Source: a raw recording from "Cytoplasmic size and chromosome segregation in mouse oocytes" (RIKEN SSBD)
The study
The authors make the cytoplasm of mouse oocytes smaller (halved) or larger (doubled), film them alongside controls during meiosis I, and ask whether cytoplasmic volume affects the spindle, which has no centrosomes, and the behaviour of the chromosomes.

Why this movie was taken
It is one of many recordings made to compare oocytes of different cytoplasmic size. Whether this oocyte is halved, doubled or control was not recorded. Left panel: confocal fluorescence, a maximum projection of 11 planes 4 µm apart, so depth is lost. The markers are not named: green (EGFP channel) is probably spindle microtubules and magenta (mCherry channel) probably chromosomes, both inferred. Right panel: transmitted light, middle plane only. There are 162 frames about 5.17 min apart, from 0 to 831.9 min; the stage at the first frame is not recorded. The field is 53 µm wide (0.119 µm per pixel). Eighteen frames are missing and black. Jumps of the whole field are probably the microscope re-centring. Images are smoothed, with fixed contrast per channel; a weak channel may show mostly background, and bleaching is uncorrected.

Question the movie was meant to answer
How do the two fluorescent signals change in shape, position and arrangement during meiosis I in this oocyte, and with what timing?

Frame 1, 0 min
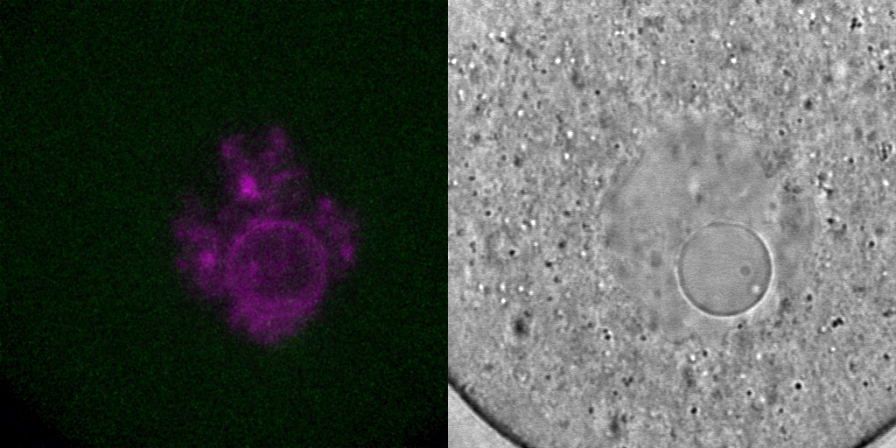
This is a fully grown mouse oocyte held in prophase I, its chromosomes still enclosed in the nucleus and no spindle built yet. The nucleus, the germinal vesicle, appears in transmitted light as a granule-free area roughly 24 µm across, holding a sharply outlined nucleolus about 11 µm wide. Chromatin, probably the mCherry-channel signal, rims the nucleolus and extends into patches and brighter foci in the surrounding nucleoplasm. Such a rim is known from fully grown oocytes competent to mature. The nuclear boundary looks indistinct in this plane, but the nucleoplasm excludes both granules and the probable microtubule marker, so the envelope is probably still closed. That marker is mostly diffuse in the cytoplasm, with one very faint patch just outside the nucleus on the side nearest the cortex, possibly a small microtubule focus.

In mouse oocytes generally, Cdk1 activation dissolves the envelope, and condensed bivalents then meet microtubules nucleated around chromatin and by many acentriolar organising centres. These sort into a bipolar spindle, which aligns the bivalents, moves to the cortex and segregates homologues into egg and polar body. A larger cytoplasm could supply more spindle material but also dilute nuclear factors and checkpoint signals, and the study probes that trade-off. This oocyte's size class is unknown.

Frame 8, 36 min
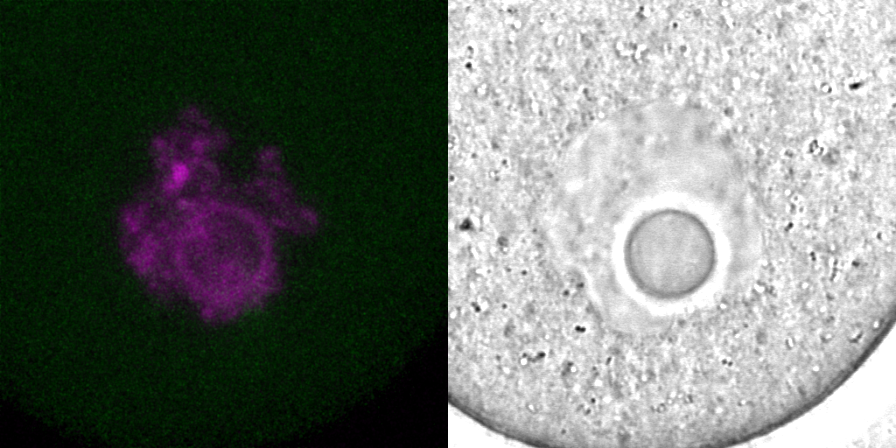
The oocyte remains in prophase I, holding its germinal vesicle intact. The nucleoplasm continues to exclude cytoplasmic granules, and the nucleolus stays round and close to 11 µm wide, whereas it normally disperses around envelope breakdown. The nuclear edge is already clear at 5 min and again near 21 min, so its faintness in the first frame was probably focal.

That edge is lobed and indented, most obviously near 21 min, and its contour varies. In other mouse oocytes, actin- and microtubule-driven cytoplasmic stirring pushes on the envelope; loosening of the lamina before breakdown could also wrinkle it, and these frames cannot separate the two.

The probable chromatin keeps its perinucleolar rim, bright foci and outlying patches. Their modest rearrangement could reflect nuclear rotation or drift in the projection, and no separate condensed bivalents are resolved. The probable microtubule marker keeps its faint focus at the nuclear margin nearest the cortex, clearest near 21 and 36 min and sometimes overlapping the nucleus in projection, so a small microtubule array probably already sits there. No spindle is assembling.

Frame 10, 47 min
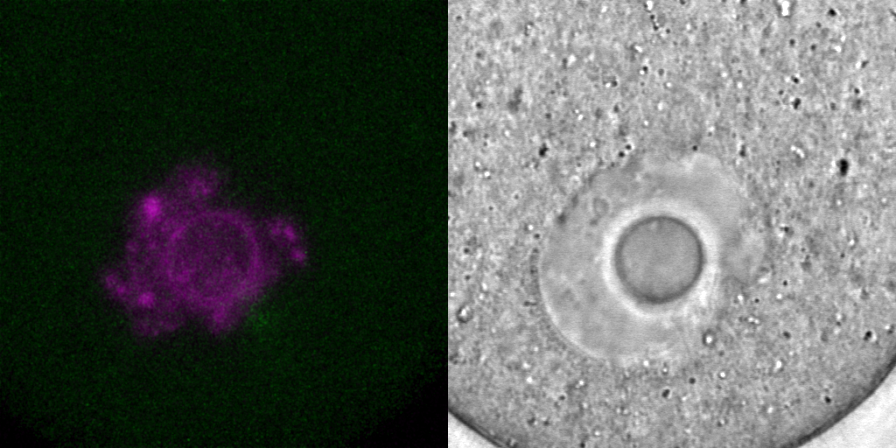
The oocyte still has its germinal vesicle, while a small microtubule focus just outside it strengthens. The probable microtubule marker forms a weak patch beside the nuclear edge nearest the cortex; the same faint patch seen earlier becomes more distinct at 41 min and about 1.5 times stronger by 47 min than at 36 min. This is therefore growth, or better focus, of an existing array rather than a new one.

The patch lies near an indented stretch of nuclear edge, which looks folded at 41 min. In other mouse oocytes, acentriolar organising centres gather at the nucleus before breakdown and, with dynein, can pull on and dent the envelope. That would fit, but the projection cannot place the patch in depth or show that it causes the fold.

Granules remain excluded from the nucleoplasm and the nucleolus stays sharp at about 10–11 µm, so general breakdown is not evident. The probable chromatin keeps its perinucleolar rim; its outlying foci look somewhat more discrete at 47 min, possibly from early condensation or simply nuclear rotation and focus.

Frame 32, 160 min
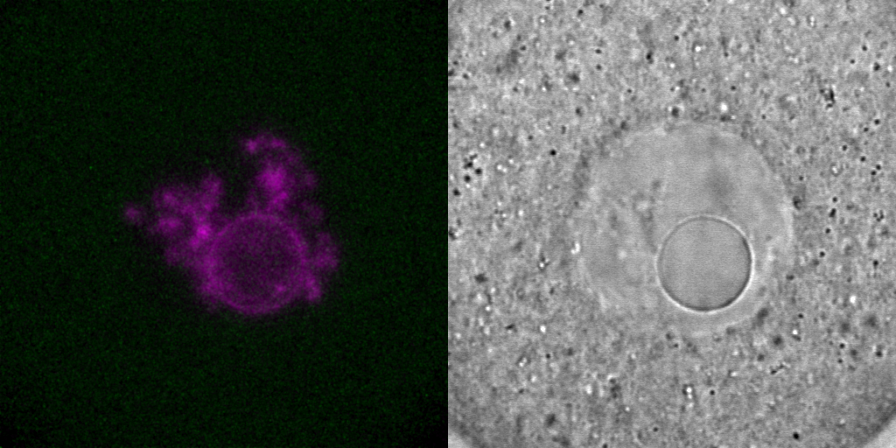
The oocyte is still holding in prophase I, with its germinal vesicle intact nearly two hours after the last note. The nucleoplasm still excludes granules and the probable microtubule marker, the nucleolus stays round at about 11 µm, and no condensed bivalents or spindle are resolved. Signalling changes before envelope breakdown would be invisible here.

The nuclear interior is mobile: the nucleolus reaches the nuclear edge by 67 min, lies nearer the middle at 83 min and is off-centre again later. Cytoplasmic stirring or nuclear rotation probably drives this. The probable chromatin rim travels with the nucleolus, while the remaining chromatin, scattered at 83 min, occupies more separated clumps by 140–160 min. Early compaction is possible, but rotation in the projection could open the same gaps.

The probable microtubule focus stays strong outside the nucleus through 88–93 min, with a second streak overlying the nucleus near 78–83 min, probably above or below it. It drops by 98 min, lingers as a faint patch to about 130–140 min, and is undetectable by 145–160 min. It was not growing directly into a spindle; dispersal, movement out of the imaged depth or bleaching could explain its loss.

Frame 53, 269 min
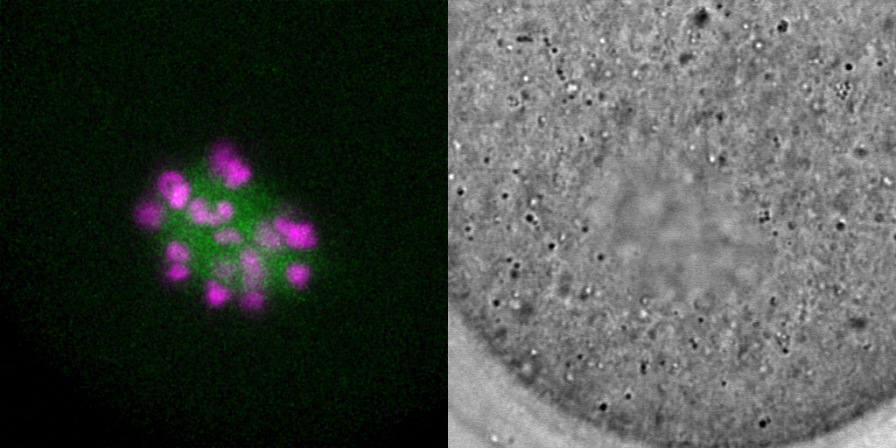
The oocyte has resumed meiosis and reached prometaphase I. Its germinal vesicle breaks down between 207 min, when the nucleolus is still sharp, and 212 min, when the nucleolus and clear nuclear outline are gone. Rising Cdk1 activity probably drives this. Condensation has already begun inside the nucleus, where the outlying chromatin thickens into strands and bright foci by 202–207 min.

As the nucleolus dissolves, the chromatin that rimmed it collapses within one frame from a shell about 11 µm wide to a much brighter ring about 6 µm across, with a strand-like arc of chromatin still attached. By 217–233 min this breaks up into compact bodies, probably bivalents, some ring-like; overlap prevents counting the 20 expected.

The probable microtubule marker lags by about 15 min: it is undetectable at 212–217 min, clear among the chromosomes at 227 min, and a dense mass by 243–269 min. Assembly there fits chromatin-driven nucleation and recruited organising centres; the early focus outside the nucleus cannot be linked to it. The chromosome cluster widens from about 16 µm at 243 min to 21 µm, many bivalents lying around the microtubule mass, probably pushed outward as it grows. The mass is slightly elongated by 269 min, but no clear bipolar spindle or metaphase plate exists yet.

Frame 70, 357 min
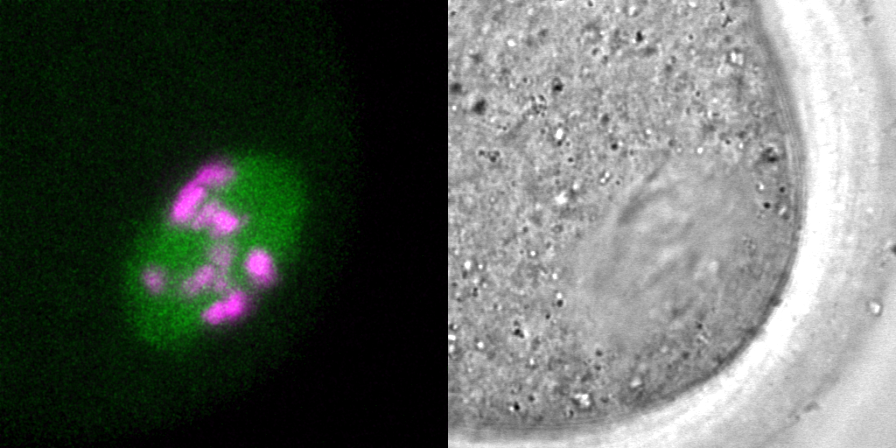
The oocyte has drawn its microtubule mass out into a bipolar spindle and is gathering bivalents toward the equator, so it is in late prometaphase I rather than established metaphase. Elongation comes first: the mass is already 26 µm long by 284 min, protrudes beyond the chromosomes by about 300 min at 27 µm, and is only slightly longer at 357 min, about 28 by 17 µm. In other mouse oocytes kinesin-5 slides antiparallel microtubules apart to elongate a round spindle and stretch bivalents (PMC12457643); that probably operates here.

Bivalents lag behind the poles. They are still spread over some 19 µm along the axis at 326–331 min, but by 346–357 min most occupy the middle half, leaving both poles clear, and several lie stretched along the spindle axis. The band is still oblique, with at least one body displaced poleward.

The nearest cortex is now about 4–5 µm from the spindle, against about 13 µm from the chromosome cluster at 269 min. The spindle axis swings about 40–45° between 315 and 357 min while the direction of the nearest cortex turns the same way, so whole-oocyte rotation probably accounts for much of the turn, and perhaps for part of the approach to the cortex.

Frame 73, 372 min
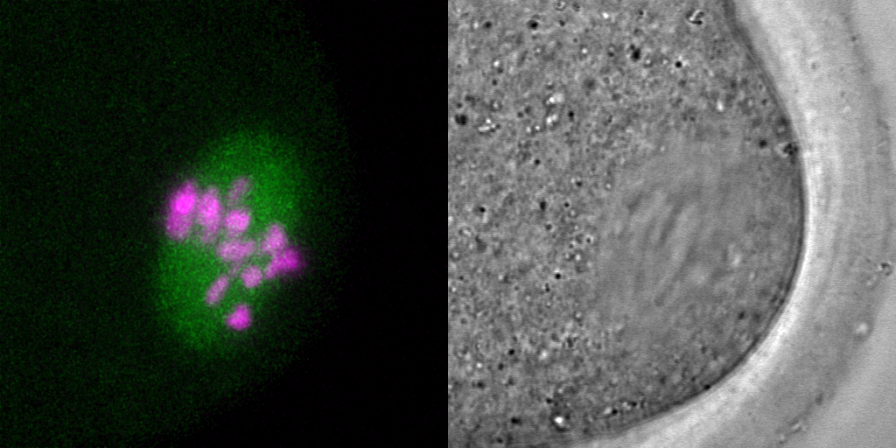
The spindle is now lining up its bivalents. They shift from the scattered, oblique band at 357 min toward a row across the equator by 372 min, with several lying side by side and stretched along the spindle axis. That orientation fits homologues pulled toward opposite poles, probably as kinetochores convert lateral contacts to end-on attachments, while chromokinesins push the arms inward.

Alignment is uneven. The displaced body on the side away from the cortex is still separate at 367 min but no longer distinguishable at 372 min, probably because it joined the row. Another stays well toward one pole at 367 and 372 min, and a fainter one lies on the opposite side, so this is still late prometaphase, with no homologue separation.

The barrel remains about 26–28 µm long while its projected axis turns by about 23°, ending nearly parallel to the nearest cortex. The direction of that cortex turns the same way by about 10°, so whole-oocyte rotation probably supplies part of the turn and spindle reorientation the rest. The spindle stays roughly 4–5 µm from the cortex, so net migration is not evident.

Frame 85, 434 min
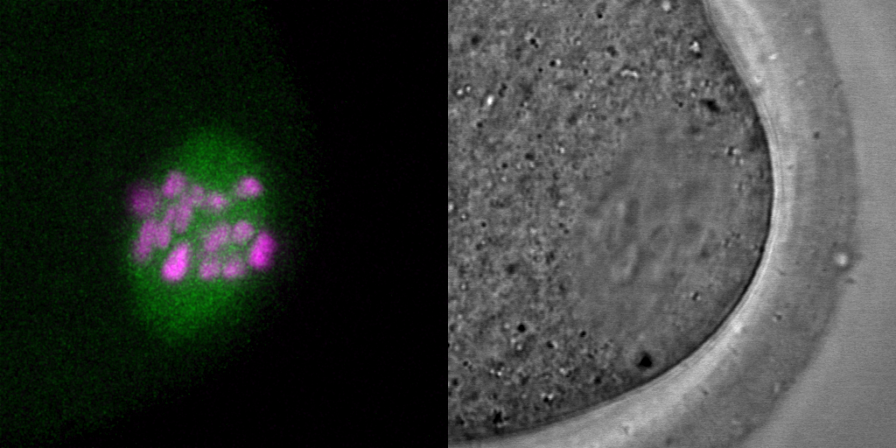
The oocyte does not keep its bivalents aligned: they gather at the spindle equator, then spread again, so it remains in prometaphase I. The band narrows from about 17 µm along the spindle axis at 372 min to roughly 11 µm at 388 min and 13 µm at 403 min, when several bivalents are drawn out parallel to the axis. It reopens abruptly to 17 µm at 408 min and stays near 15–16 µm through 424 min as individual bodies move toward either pole, and is still about 15 µm at 434 min.

In other mouse oocytes, bivalents go through repeated rounds of attachment, Aurora B/C-driven release and reattachment before stable biorientation. That probably explains these excursions. Spindle tilt in the projection is a weaker explanation, because the barrel's length hardly changes as the band opens. The two loose rows at 434 min are not evidence of anaphase, because similar bodies stay interspersed between them and no sustained poleward separation follows.

The spindle stays about 26–28 µm long and nearly parallel to the cortex, its axis swinging by about 20° and back. It lies within about 2–4 µm of the cortex, and its chromosomes keep their distance of about 12 µm, so no net migration is apparent.

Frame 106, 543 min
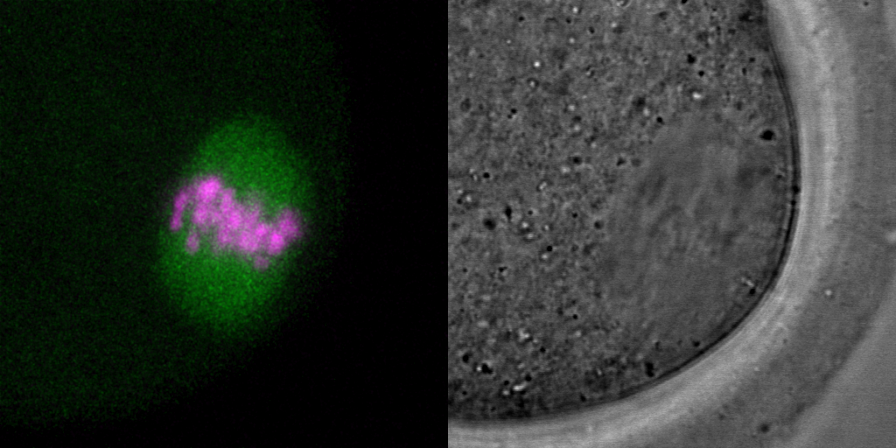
The oocyte forms its tightest equatorial plate so far but does not hold it, so this is the prometaphase-to-metaphase transition rather than anaphase. The bivalents close up between 486 and 506 min, from a ragged band about 12 µm thick along the spindle axis to a bar roughly 6–8 µm thick, which holds for only about 10 min. By 527 min they have loosened to about 11 µm, in two partial groups with bodies stretched along the axis. By 543 min most have rejoined in a band near 8–9 µm, with a few still outlying.

Continued correction of unstable attachments probably drives this; stretched bivalents fit tension from both poles. The spindle keeps both its projected length and its axis as the band opens at 527 min, and the axis swings by only about 10° afterwards, as the bivalents regroup. Tilt is therefore unlikely to be the main cause of the loosening. The groups rejoin, so homologues have not separated, consistent with cohesin still holding them.

The spindle stays about 25–26 µm long. Its gap to the nearest cortex remains about 2–4 µm and the chromosomes stay about 11 µm inside, so it holds its place under the cortex.

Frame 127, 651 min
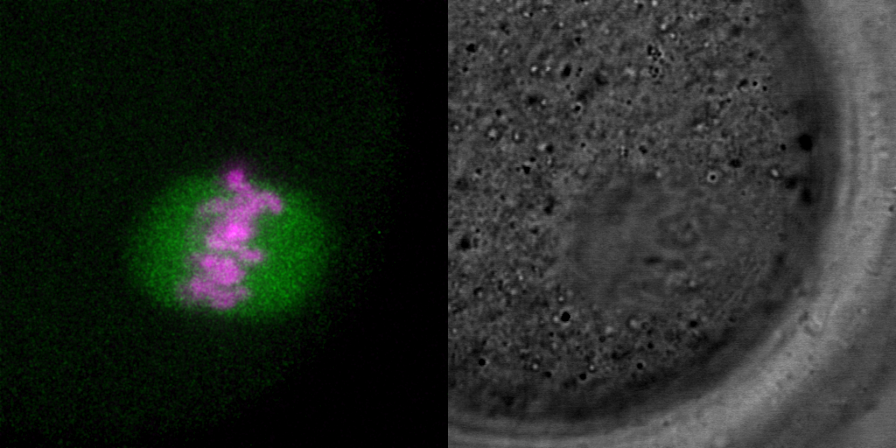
The oocyte turns its spindle from parallel to the nearest cortex to pointing toward it, and closes its bivalents into an equatorial band again, so it is still in late prometaphase to metaphase I. The turn amounts to about 95–105° in projection and proceeds steadily from about 548 to 640 min. The microtubule signal rounds up from about 26 µm long to roughly 18 by 21 µm at 599–615 min, then lengthens to about 25 µm along the new axis. A spindle tipping through depth would look like this. The nearest cortex stays on almost the same side throughout most of the turn, which favours the spindle turning within the oocyte, perhaps by actin-based forces, over simple in-plane rotation of the whole cell; a roll through depth remains possible. Brief loss and rebuilding of bipolarity is less likely but not excluded.

Many separate bivalents are visible at 579–615 min, probably because the plate is seen partly face-on. At 630 min one body is drawn out about 10 µm along the axis, probably a bivalent under strong bipolar tension, or two overlapping. By 651 min most form a band about 9 µm thick, with one body at the spindle margin. Homologues have not separated.

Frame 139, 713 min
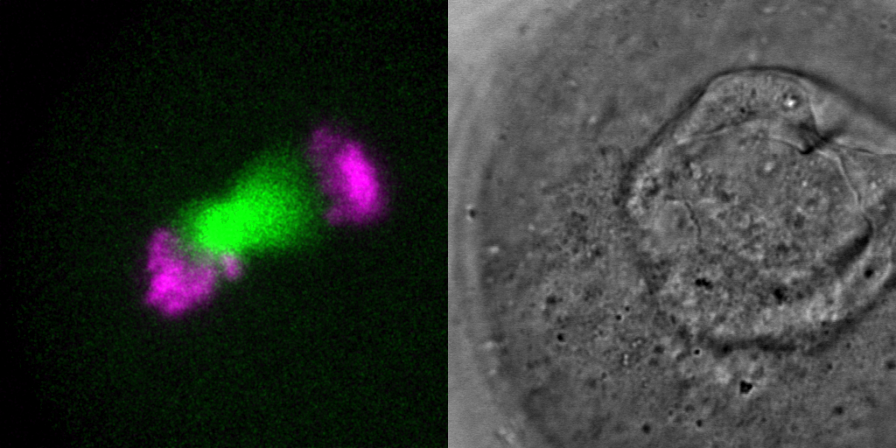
The oocyte enters anaphase I, separates its homologues and starts extruding a polar body. The band seen at 651 min was metaphase about to end: by 661 min two chromosome groups lie about 17 µm apart, and by 672 min about 24 µm. Anaphase thus begins roughly 7.3–7.6 h after envelope breakdown, within the 7–9 h reported for other mouse oocytes (PMC6168559). APC/C activation and separase cleavage of arm cohesin probably triggered it. Both groups reach the spindle ends, leaving microtubules mainly between them.

The cortex already bulges beside one chromosome group at 661 min. By 682 min that lobe is nearly 30 µm across and is joined, at an indentation, to a second outlined lobe overlying the spindle; by 692 min the two read as one folded protrusion. The indentation lies at one spindle end rather than at the midzone, so it is probably a fold and not the cleavage furrow. Actin-driven protrusion probably forms the polar body. The axis turns steadily by about 125° and foreshortens at 687–703 min, so the division tips through depth and the first bulge does not reveal which set will be expelled.

The remaining microtubules brighten from 672 min and narrow by 698–713 min, consistent with midzone bundling, though end-on viewing adds brightness. Abscission is not visible. A small body sits beside one group, possibly a straggler; no chromatin bridge is evident.

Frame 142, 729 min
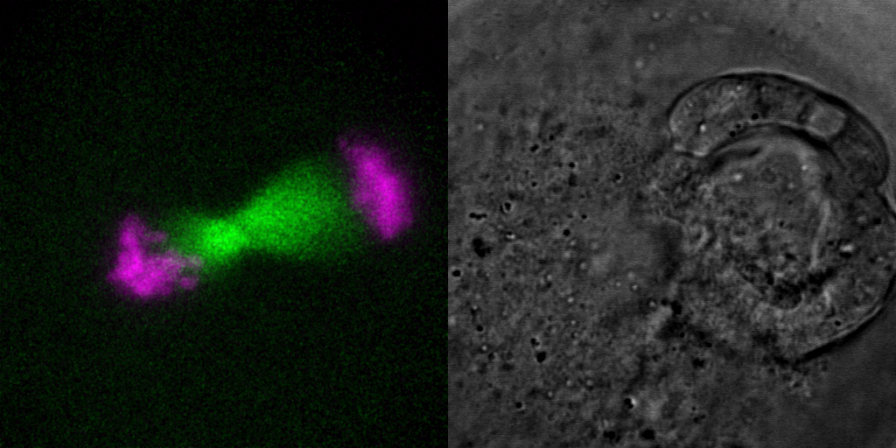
The oocyte is in late anaphase to telophase I, with its furrow pinching the spindle while one homologue set passes into the polar body. The sets move from about 23 to 29 µm apart, probably through antiparallel microtubule sliding, although rotation of the division axis toward the image plane could add to this. The probable microtubule marker changes from a broad mass to an hourglass with a waist about 5 µm wide. That waist lines up with the neck of the protrusion, which fits an actomyosin ring compressing a bundled midzone. Microtubules remain continuous through it, so abscission is not evident.

The protrusion is now seen more from the side: the compact set lies inside it and the ragged set in the oocyte. Followed back through the rotation, the compact set is the one that lay away from the bulge at 661 min, so that bulge was probably a side lobe of the polar body rather than its chromosome-bearing end. The possible straggler stays with the oocyte set, leaving no visible bridge.

The waist is nearer the oocyte set, about 11 versus 17 µm. The protrusion is about 27 µm wide, near 40% of the oocyte diameter suggested by the curve of its cortex, which is close to normal for mouse polar bodies (about 41–43%, PMC7341875). The crescent-shaped compartment capping it could be a folded lobe or a cytoplasmic fragment.

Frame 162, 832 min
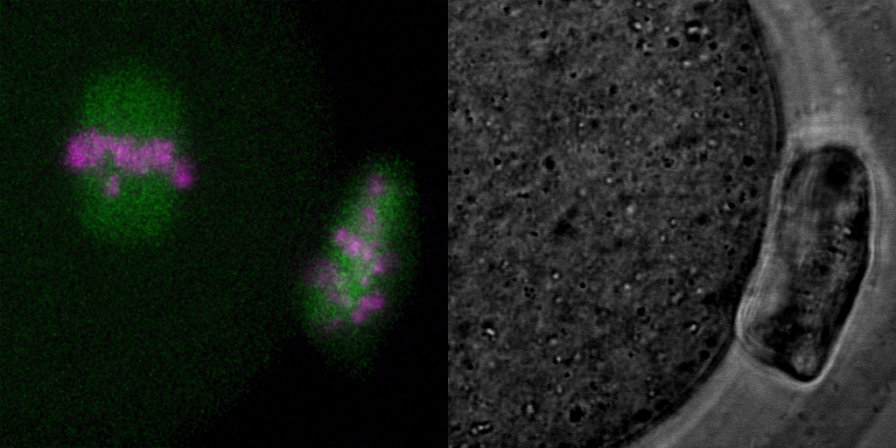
The oocyte separates its midzone, completes the polar body and goes directly into meiosis II, ending with a probable metaphase II plate. At 739 min a narrow gap crosses the microtubules at the waist, where the marker falls to about half of its flanks. This resembles the dark zone of a meiotic midbody (PMC10654508). At 744 min the homologue sets are about 33 µm apart with almost no bridge, and by 749 min no link is visible, so the midzone has disassembled. Abscission itself is not shown: in other mouse oocytes midbody arms persist into metaphase II (PMC10654508).

The chromosomes stay condensed without re-forming nuclei, consistent with Cdk1 activity recovering. At 765 min they are scattered along a microtubule mass about 27 µm long, which rounds up by 780 min. By 796 min it is a bipolar spindle with an equatorial band, tightening to about 5 µm at 832 min, with one or two outliers. This is much faster than in meiosis I, as known for mouse meiosis II, whose cytoplasm carries more spindle-organising factors (PMC7253481). The spindle lies parallel to the nearby cortex, about 15 µm inside it in projection.

The polar body keeps microtubules around its chromosomes without a stable plate. Its chromosomes stretch into a bent band by 780 min, and from 806 to 822 min split between a brighter compact array and a dimmer lobe. The two are no longer distinct at 832 min, favouring folding or rotation over fragmentation, including for the earlier crescent.

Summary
A mouse oocyte divides its chromosomes without centrosomes, building a spindle around them and moving one homologue set into a polar body. This oocyte keeps its germinal vesicle to 207 min, with a faint microtubule focus beside it for about the first 130 min. By 212 min the envelope and nucleolus are gone and the perinucleolar chromatin has collapsed into a bright ring, probably through Cdk1 activation. Microtubule signal appears among the chromosomes by 227 min, and motors probably draw it into a bipolar barrel by about 300 min. Bivalents follow, gather at the equator by 388 min but repeatedly spread, narrowing most at 506 min; correction of unstable attachments probably explains this. From about 548 to 640 min the spindle turns by 95–105° in projection, from parallel to the cortex to pointing toward it. Homologues align at 651 min and have separated by 661 min, probably after APC/C and separase removed arm cohesin. The division axis then turns through depth as a folded polar body emerges. The furrow pinches the midzone at 729 min, a midbody-like gap appears at 739 min and no bridge remains by 749 min. Without re-forming nuclei, the oocyte builds a second spindle by 796 min, with a probable metaphase II plate at 832 min.

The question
The movie answers the descriptive question clearly for the main sequence. Chromatin changes from a nucleolar rim (0–207 min) to condensed bodies (212–269 min), an imperfect equatorial band (372–651 min) and two separating sets (661 min). Microtubules change from a faint focus to a mass (227–269 min), barrel (about 300 min), hourglass (729 min) and two separate arrays (749–832 min). Anaphase begins about 7.3–7.6 h after breakdown, within the 7–9 h reported for mouse oocytes (PMC6168559). The answer is only partial for attachment, chromosome number and segregation accuracy, because projection overlaps bivalents and tilt can mimic misalignment. Marker identities are inferred. The early cortex curves with a radius of about 35–36 µm, suggesting a diameter near 70 µm, and three other recordings measured in the same way give radii of about 26–30 µm. This oocyte is therefore relatively large and probably not halved, but its size class is not established, so the movie cannot show whether cytoplasmic size matters.

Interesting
First, chromosomes realign about 31 min after lying scattered at 765 min, whereas bivalents take roughly 3.4 h from the first elongated spindle to their first tight plate. Spindle formation is known to be faster in mouse meiosis II, where Prc1 and other organising factors are more abundant (PMC7253481); inherited microtubules or easier biorientation of sister pairs could also help. I am confident of the contrast, not its cause; brief microtubule depolymerisation after anaphase, then washout, would test inheritance.

Second, the polar body retains condensed chromosomes and an elongated microtubule array at 832 min, perhaps because it shares the oocyte's M-phase state. Three other recordings also show polar bodies with chromosomes in spindle-like arrays, so this is not peculiar to this cell. I am unsure that the array is a functional spindle. A Cdk1 activity reporter and kinetochore labelling in both compartments would test this.

Third, the second spindle lies about 15 µm from the visible cortex, although metaphase II spindles are normally held close and parallel to it (PMC8448345). Incomplete repositioning is possible, but it may touch cortex above or below, so confidence is low. Full-depth imaging with membrane and actin labels, continued for several hours, would decide.

